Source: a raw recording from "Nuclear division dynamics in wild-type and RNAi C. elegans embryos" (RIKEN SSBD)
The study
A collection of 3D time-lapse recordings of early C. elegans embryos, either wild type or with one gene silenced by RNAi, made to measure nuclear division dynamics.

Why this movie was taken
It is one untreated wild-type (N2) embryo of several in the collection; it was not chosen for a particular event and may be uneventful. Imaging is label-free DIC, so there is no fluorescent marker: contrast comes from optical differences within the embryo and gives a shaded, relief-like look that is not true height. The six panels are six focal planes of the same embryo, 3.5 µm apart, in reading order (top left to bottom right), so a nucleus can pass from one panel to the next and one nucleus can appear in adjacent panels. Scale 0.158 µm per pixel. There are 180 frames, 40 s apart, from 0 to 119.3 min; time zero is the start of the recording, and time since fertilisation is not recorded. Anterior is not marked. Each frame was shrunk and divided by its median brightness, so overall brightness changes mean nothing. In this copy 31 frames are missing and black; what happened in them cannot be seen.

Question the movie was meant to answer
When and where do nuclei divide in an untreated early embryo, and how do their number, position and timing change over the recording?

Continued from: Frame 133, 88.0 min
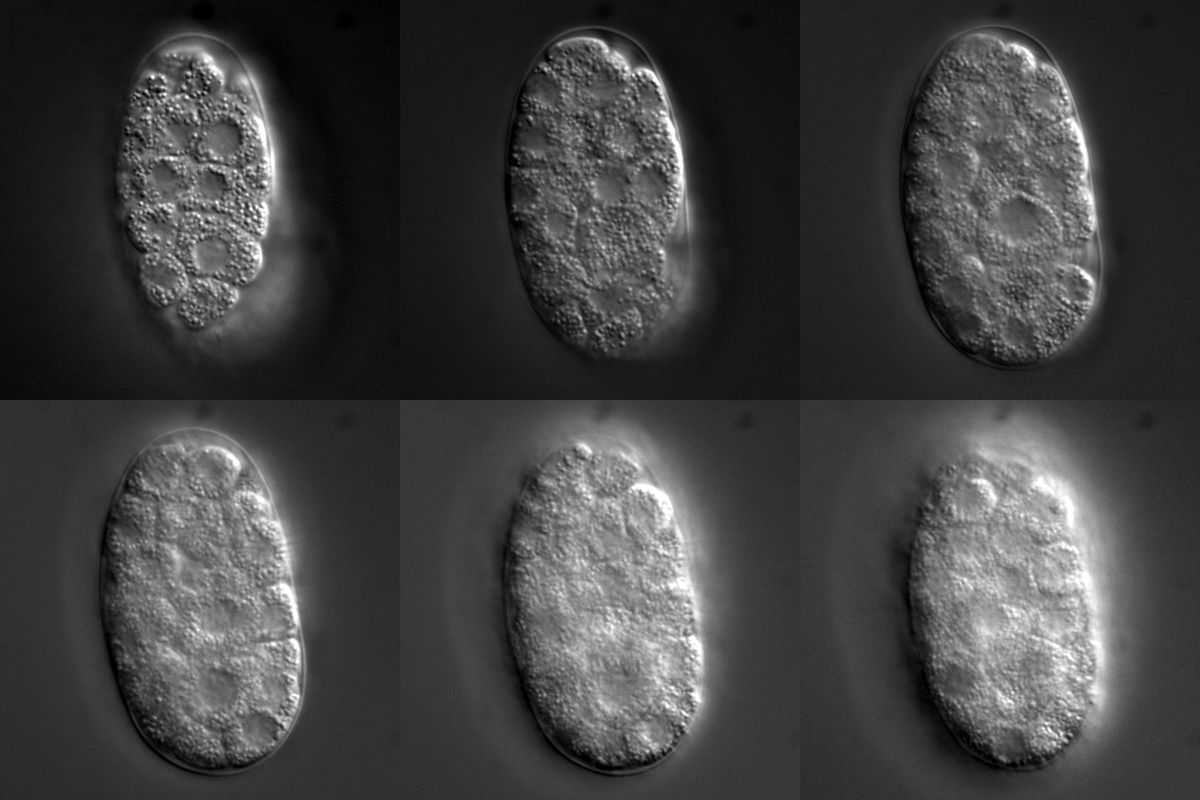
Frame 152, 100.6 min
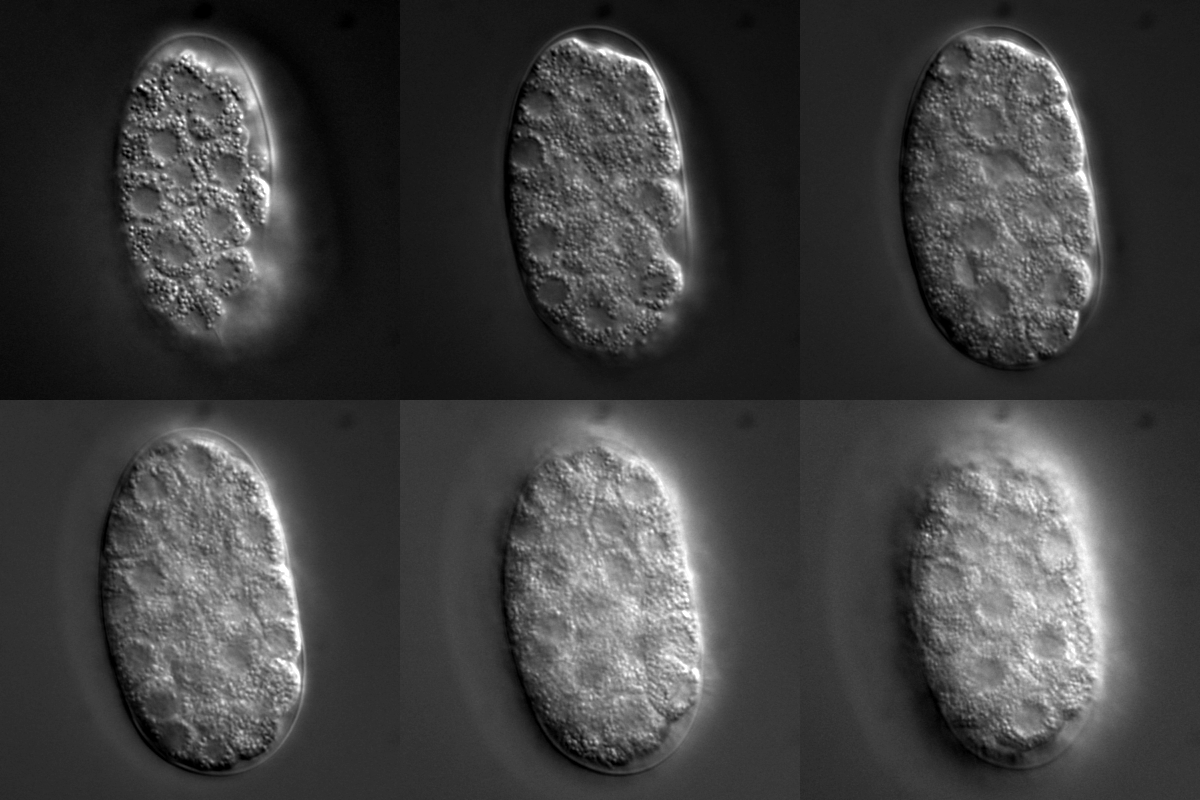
The AB descendants have returned to interphase, while Ea and Ep, now inside the embryo, and then the MS cells divide. Small AB nuclei spread across the shallow and deep tissue, becoming distinct in the deepest plane by 94.6 min. The rounded anterior cells flatten together, as expected when cortical tension falls after cytokinesis. No new synchronous AB round begins, fitting their lengthening cycle.

Ea and Ep each keep one swollen nucleus at 90.0 min. By 91.3 Ea's has given way to two separating clearings; Ep's lengthens at 92.0 and parts by about 93. Both therefore divide about 39 min after E furrowed and 19-20 min after MSa and MSp, and their four daughter nuclei stay in the interior. In other work, Ea and Ep take 40-42 min against 22-24 for MSa and MSp, and WEE-1.1 supplies part of that delay (PMC4152275). The new membranes are not resolved.

The four MS nuclei vanish between about 94.6 and 97.3, some 23-25 min after their previous division, and smaller nuclei occupy their region by 100.6. Rounded cells bulge along the shallow ventral flank from 94.6, and clefts persist between them at 100.6. MS mitotic rounding probably contributes, with gastrulation-related rearrangement as an alternative; apical constriction remains unresolved.

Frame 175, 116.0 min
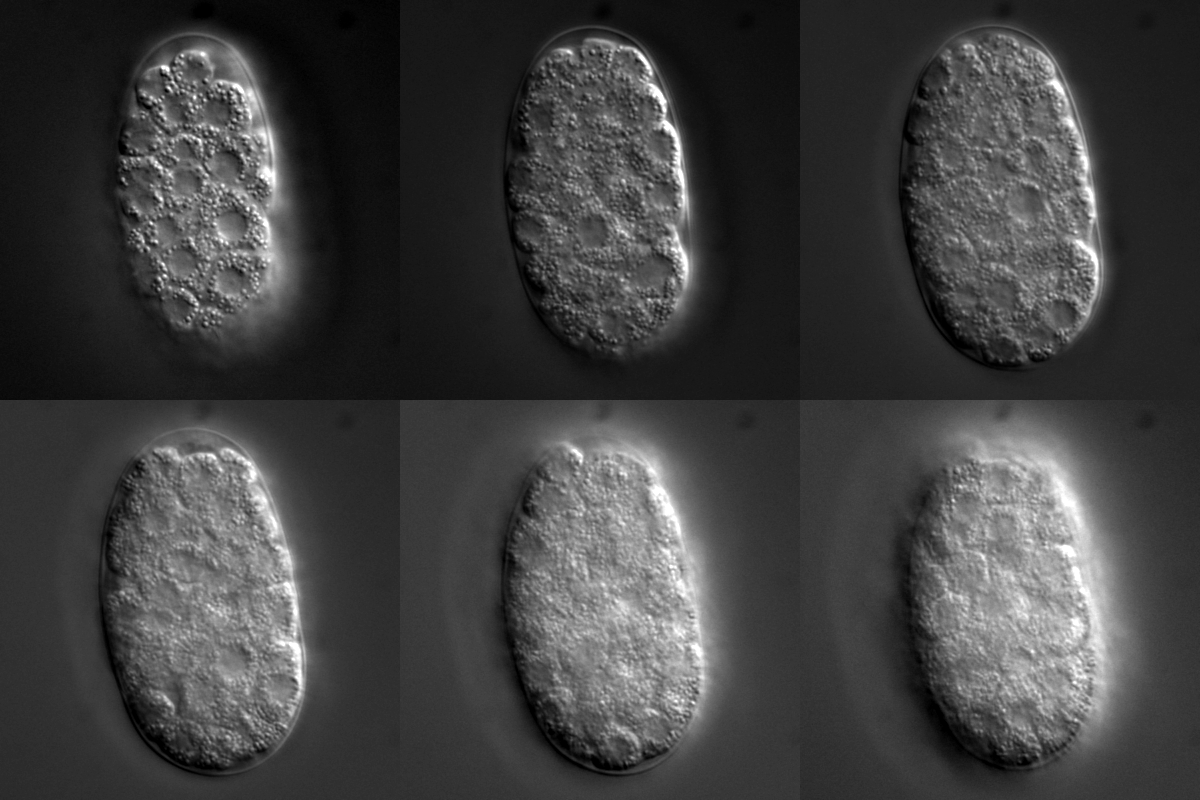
The AB lineage goes through another mitotic round, which would take it from 32 to 64 cells and the embryo to roughly 80-90 if every cell completes it. Large nuclei fill the shallow and deep tissue and are still intact in both at 108.6 min. Those in the deepest planes lose definition from about 110, and most of the shallower ones by 113.3; by 116.0 small rounded cells with small nuclei crowd the anterior end and line the surface. The round comes about 26 min after the last, so lengthening continues modestly and synchrony is looser.

Large nuclei remain in the shallow posterior-ventral tissue and in the interior. The interior set includes the four nuclei born when Ea and Ep divided, so the gut precursors sit out this AB round, still undivided some 23 min after their birth. The shallow ventral ones are probably MS descendants, though they were not followed individually. Two posterior-dorsal nuclei, probably C descendants, fade between 110.6 and 116.0, fitting mitotic entry.

The ventral clefts close by 108.0, and a row of small cells later occupies that flank. Post-mitotic relaxation and spreading over ingressed cells could both contribute; apical constriction remains unresolved.

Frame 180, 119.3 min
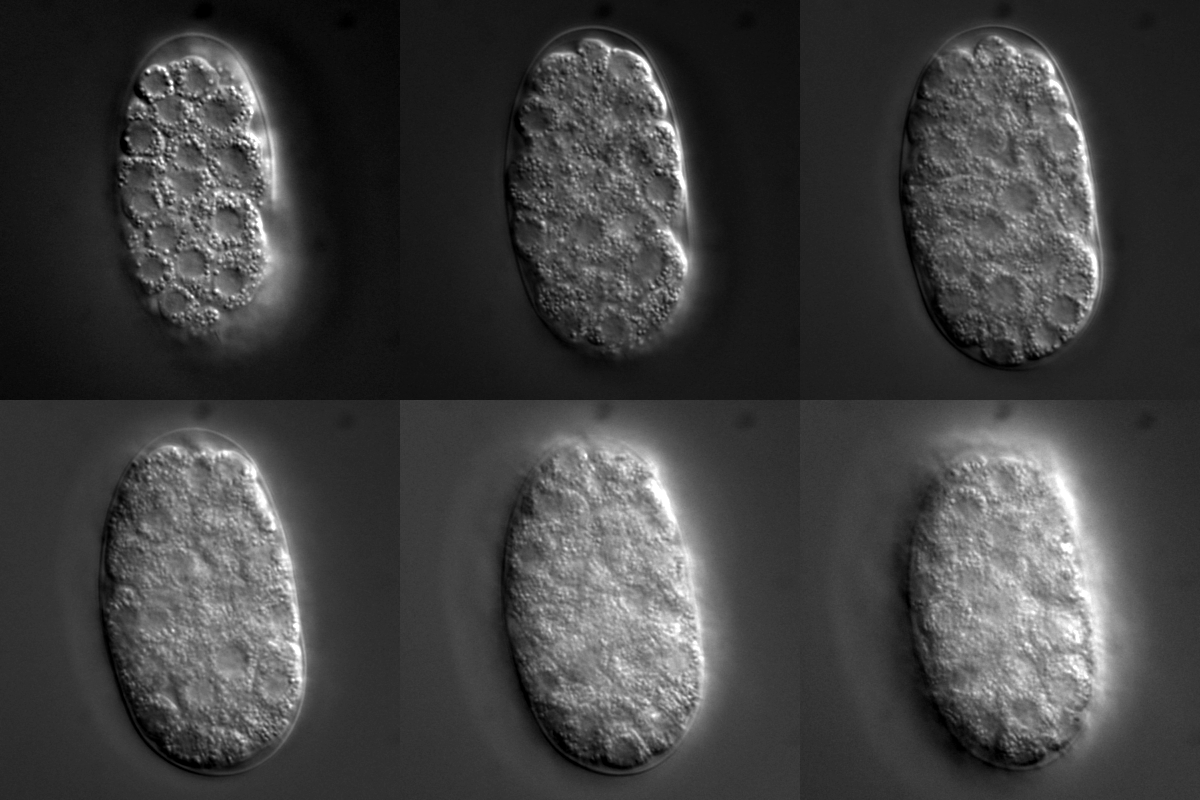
The AB descendants leave mitosis and re-enter interphase. By 119.3 min, small granule-excluding nuclei are rounder and sharper across the shallow tissue, especially anteriorly, and several reappear in the deepest plane, as expected when envelopes seal and import resumes. Anterior cells still bulge individually, so they have probably not fully relaxed or flattened together after cytokinesis.

Large nuclei persist in the posterior-ventral cells, which have not divided with AB and are probably slower, non-AB cells. The four interior nuclei from Ea and Ep also stay whole, about 26 min after their birth. Rounded nuclei become clear in posterior-dorsal tissue, supporting the earlier inference that C descendants were dividing, although individual daughters cannot be traced. A small cell with a clearer nucleus emerges at the posterior pole; its lineage is uncertain.

The ventral notch beside the large cells remains, so the surface is still rearranging, but gastrulation movements are not resolved here.

Over the recording, AB rounds slowed from about 14 to 26 min and lost synchrony, while position and lineage continued to set division order.

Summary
The *C. elegans* zygote builds its lineages through polarised, unequal divisions; differing cell-cycle lengths then set each lineage's timing. At 0 min the pronuclei are pressed together. The spindle region then aligns with the long axis, and cleavage before 6.7 min gives larger AB and smaller P1. AB divides at about 18-19 min and P1 by 20 min. ABa and ABp divide across the embryo's depth at about 31-33 min with a rapid skew, followed by EMS and then P2. Eight cells are present by 40-41 min. P3 splits into D and P4 at about 63 min.

Each nucleus repeats a cycle: it re-forms near the new boundary, swells, moves inward, then dissolves as its envelope breaks down. AB nuclei dissolve again at about 44, 61, 86 and 112 min, while MS, E, C and the germline run slower. Ea and Ep move inward from about 74 min and divide inside at 91-93 min. In other work, PAR polarity drives the inequalities and PLK-1 and CDC-25 help time mitosis; DIC shows neither directly.

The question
The movie answers this clearly to about 28 cells and partly afterward. AB divides before P1 (17.3-20.0 min), ABa/ABp before EMS and P2 (30.7-38.0), the four AB cells before MS, E and C (44-57), and P3 last of its generation (62.7). MSa and MSp divide at 72 min and C's daughters at about 80. P0, AB, P1 and EMS divide broadly along the long axis; ABa and ABp divide left-right. AB rounds lengthen from about 14 min to 17, 24 and 26 min and lose synchrony. Nuclei rise from four (27.3) to eight (41.3), about 24 by 66.6, 28 by 81 and 44 by 88, and probably 80-90 by the end. Later totals are estimates: six planes, crowding and missing frames prevent tracing every nucleus.

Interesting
1. *Nuclei shrink as cells shrink.* Nuclei are about 6.6-7.5 µm across at 27.3 min but only about 3.5 µm at 109 min, when AB nuclei are full-grown before mitosis. Size may follow cytoplasmic volume or importin supply. The trend is fairly certain. Measure peak volumes with a nuclear-envelope marker, in normal and small embryos.

2. *Left-right skew builds within a few minutes.* It is visible by 30.7 min, fastest to 31.3, and continues to about 33: the shallow AB halves slide posteriorly while ABa's deep half moves anteriorly. This fits chiral actomyosin flow (PMC7394549); the skew is clear, its cause inferred. Image myosin and spindles every few seconds, then alter RhoA signalling.

3. *Ea and Ep move inside before they divide.* Their nuclei go 5-6 µm inward by 88 min and split about 39 min after E furrowed, 19-20 min after MSa and MSp. Delayed mitosis may help ingression, but *wee-1.1* mutants that shorten this cycle from 42 to 32 min reportedly still gastrulate (PMC4152275), so the full delay may not be needed. The nuclei were followed through ingression, so confidence in the timing is fairly high; the cause is open. Track membrane and myosin markers while forcing still earlier division.

